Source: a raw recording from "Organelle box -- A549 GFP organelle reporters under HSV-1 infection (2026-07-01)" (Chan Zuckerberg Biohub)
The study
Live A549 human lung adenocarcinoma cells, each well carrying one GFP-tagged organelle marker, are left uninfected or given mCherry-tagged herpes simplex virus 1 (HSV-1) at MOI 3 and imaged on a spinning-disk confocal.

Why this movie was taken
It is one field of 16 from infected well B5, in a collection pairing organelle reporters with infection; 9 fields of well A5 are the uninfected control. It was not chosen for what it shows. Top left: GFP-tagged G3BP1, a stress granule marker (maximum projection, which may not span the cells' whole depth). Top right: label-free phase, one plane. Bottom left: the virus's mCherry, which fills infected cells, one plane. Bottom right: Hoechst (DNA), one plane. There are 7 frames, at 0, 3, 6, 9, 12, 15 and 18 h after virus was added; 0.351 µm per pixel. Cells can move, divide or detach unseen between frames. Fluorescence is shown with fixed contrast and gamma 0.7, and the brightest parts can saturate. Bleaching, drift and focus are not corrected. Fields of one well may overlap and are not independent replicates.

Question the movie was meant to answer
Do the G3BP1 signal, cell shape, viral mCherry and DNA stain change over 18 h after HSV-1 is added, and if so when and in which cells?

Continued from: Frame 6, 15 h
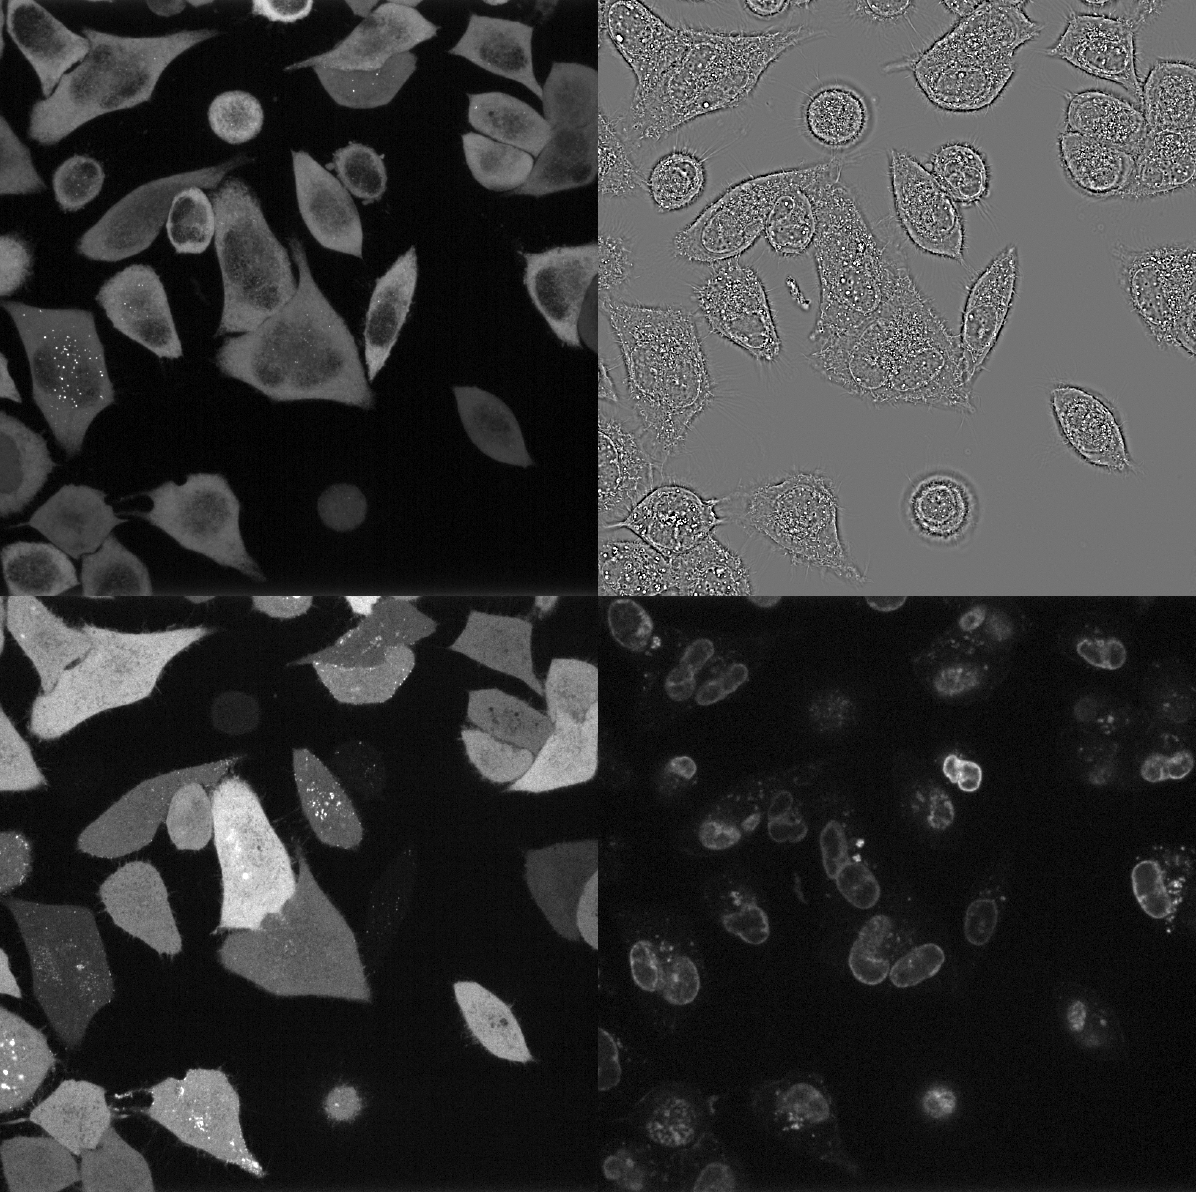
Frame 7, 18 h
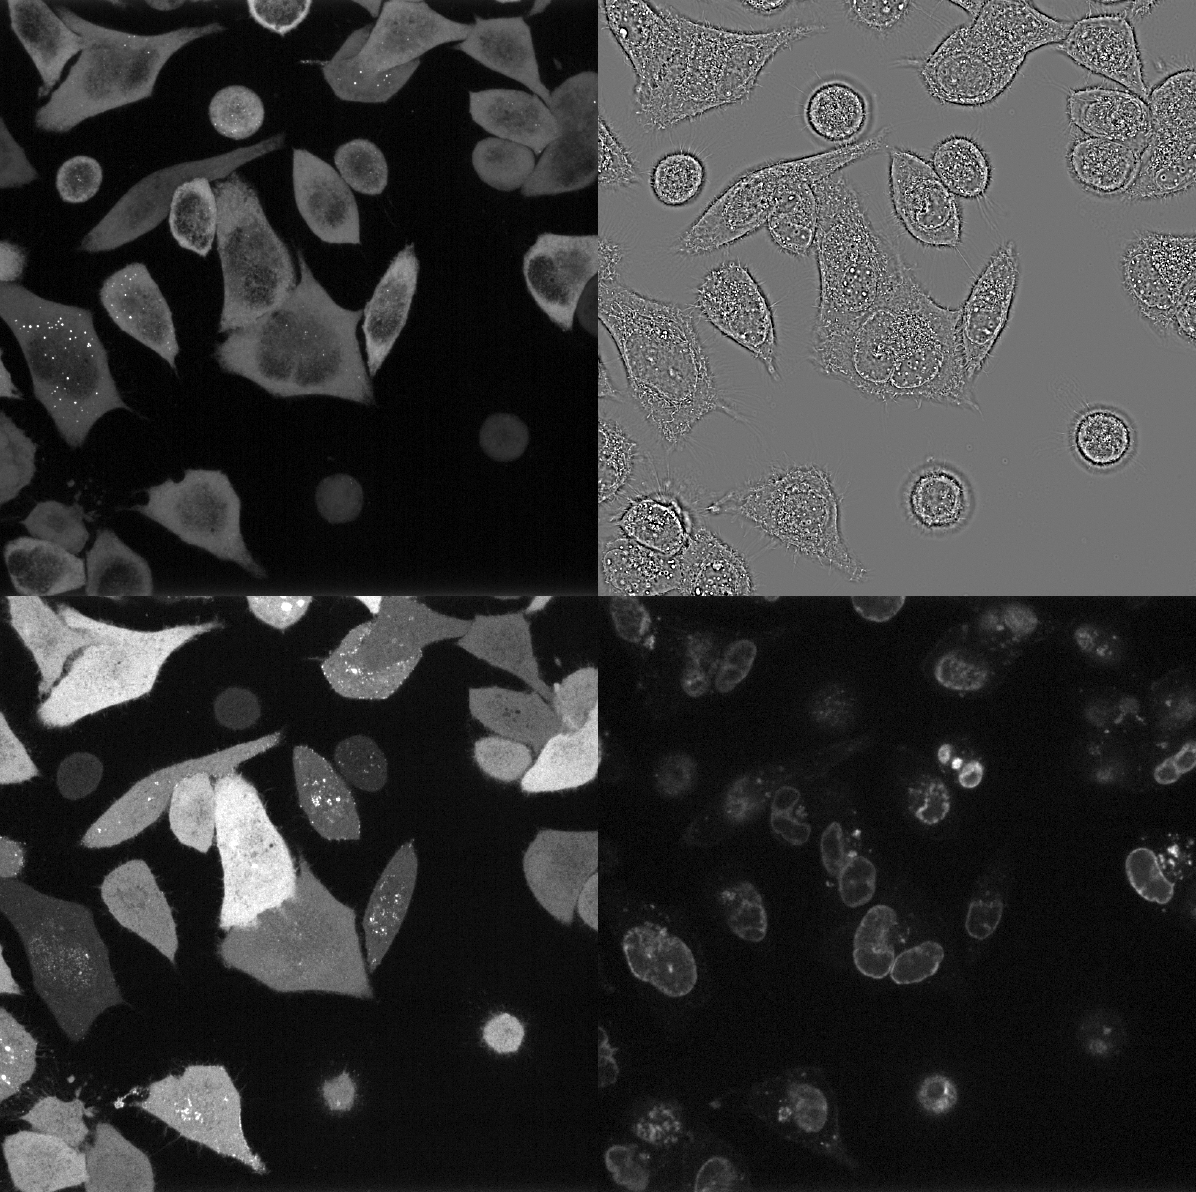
Viral expression now reaches the last holdouts. The former triangular cell gains mCherry sharply, about fifteen-fold since 15 h, with bright specks, while its G3BP1 stays almost free of bright puncta. The third holdout, barely above background at 15 h, now shows clear but still low mCherry and has become a small round cell. Clearance of puncta thus preceded strong expression, which fits early viral suppression, though unaided clearance remains possible.

High expression does not exclude puncta, however. The large respread cell keeps its bright G3BP1 puncta, with mCherry level since 12 h and specks that do not coincide with them, so these are not one signal seen in both channels. Bright puncta have also become more numerous in a strongly mCherry-positive cell beside the gap, and a few persist in an mCherry-rich cell at the upper edge. These could be late stress granules or other G3BP1 bodies.

The once-blebbed cell is round and smooth, and its bright bilobed nucleus now appears as separate compact bodies. Nuclear fragmentation, perhaps apoptotic, is likely, although one plane could slice through lobes. The isolated spindle has rounded while staying mCherry-bright, so its membrane probably still retains protein. The isolated round cell again shows a Hoechst rim, so its 15 h patch was probably defocus. Near it in the lower sheet, a contracting cell is now bordered by mCherry-positive fragments where it was joined to its neighbour by threads.

The proposed 12 h syncytium remains separate from the brightest cell.

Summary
Before infection could act, A549 cells form a loose sheet with diffuse cytoplasmic G3BP1. Viral mCherry starts in one contracted cell at 3 h, covers about half of the cell area by 9 h and nearly all by 18 h, so onset is strongly staggered. Adhesion fails early: cells cover 67% of the field at 0 h and 38% at 9 h, many contracting before detectable mCherry, and some later respread. In two uninfected fields the cells instead spread from about 60% to 95% and keep dividing.

Small G3BP1 puncta appear at 6–9 h, mostly in mCherry-negative cells, and usually fade around or before mCherry becomes plain; a few mCherry-positive cells keep or gain them. In other work HSV-1 proteins oppose PKR-driven arrest, and granules form late in vhs-defective infection but were not seen with two wild-type strains [PMC4810271]; suppression fits but was not measured. Hoechst retreats to nuclear rims from about 9 h, probably as replication compartments displace chromatin. Neighbours probably fused twice, at 3–6 h and 9–12 h. Nuclear exclusion of G3BP1 weakens across the field at 6 h (nuclear-to-cytoplasmic ratio 0.28 to 0.57) and stays weak to 18 h, even in broad respread cells, so thickness explains only part of it.

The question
Largely answered. All four signals change: mCherry from 3 h, unevenly; shape from 3 h, both rounding and respreading; G3BP1 puncta in a subset from 6 h, and its nuclear exclusion widely from 6 h; Hoechst rims in several nuclei at 9 h and a third to a half of resolved nuclei at 12–18 h. Two uninfected fields show no mCherry, no sheet retraction, ratios of 0.23–0.30 and few rims, and two other infected fields repeat the retraction, exclusion loss and rims, so these follow infection. Puncta are less specific: one uninfected cell also shows a bright cluster. The inverse link between puncta and mCherry is best shown by the triangular, blebbed and third holdout cells (9 to 15 h) and is broken by at least three mCherry-positive cells. mCherry lags infection, 3 h sampling hides order, and puncta were not verified as stress granules. Nuclear Hoechst also dims by roughly 45% in the controls, so much of its dimming is not viral.

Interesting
1. Probable cell fusion, twice: at 6 h the brightest cell holds two nuclear profiles and the summed G3BP1 of two former neighbours; by 12 h two neighbours with different G3BP1 become one binucleate cell with even mCherry, still separate from the brightest cell at 18 h. This could reflect glycoprotein-driven fusion. Fairly sure. Test with a membrane dye, minute-scale imaging, mixed-colour cells and gB-blocking antibody.

2. Reversible rounding: several contracted cells respread as mCherry rises; one isolated cell is round at 3–9 h, spindle-shaped at 12–15 h and round again at 18 h. Adhesion may be switching rather than simply failing. Sure of the shapes, unsure of the cause. Test with actin and focal-adhesion reporters.

3. Persistent puncta with stalled expression: one mCherry-positive cell gains G3BP1 puncta from 9 h and keeps them to 18 h, while its mCherry stays level from 12 h as most infected cells brighten. The puncta do not coincide with its mCherry specks. Translation arrest restraining the virus, or a weak infection, could explain it. One cell, low confidence. Test with poly(A) RNA and TIA-1 staining, cycloheximide sensitivity and nascent-protein labelling.

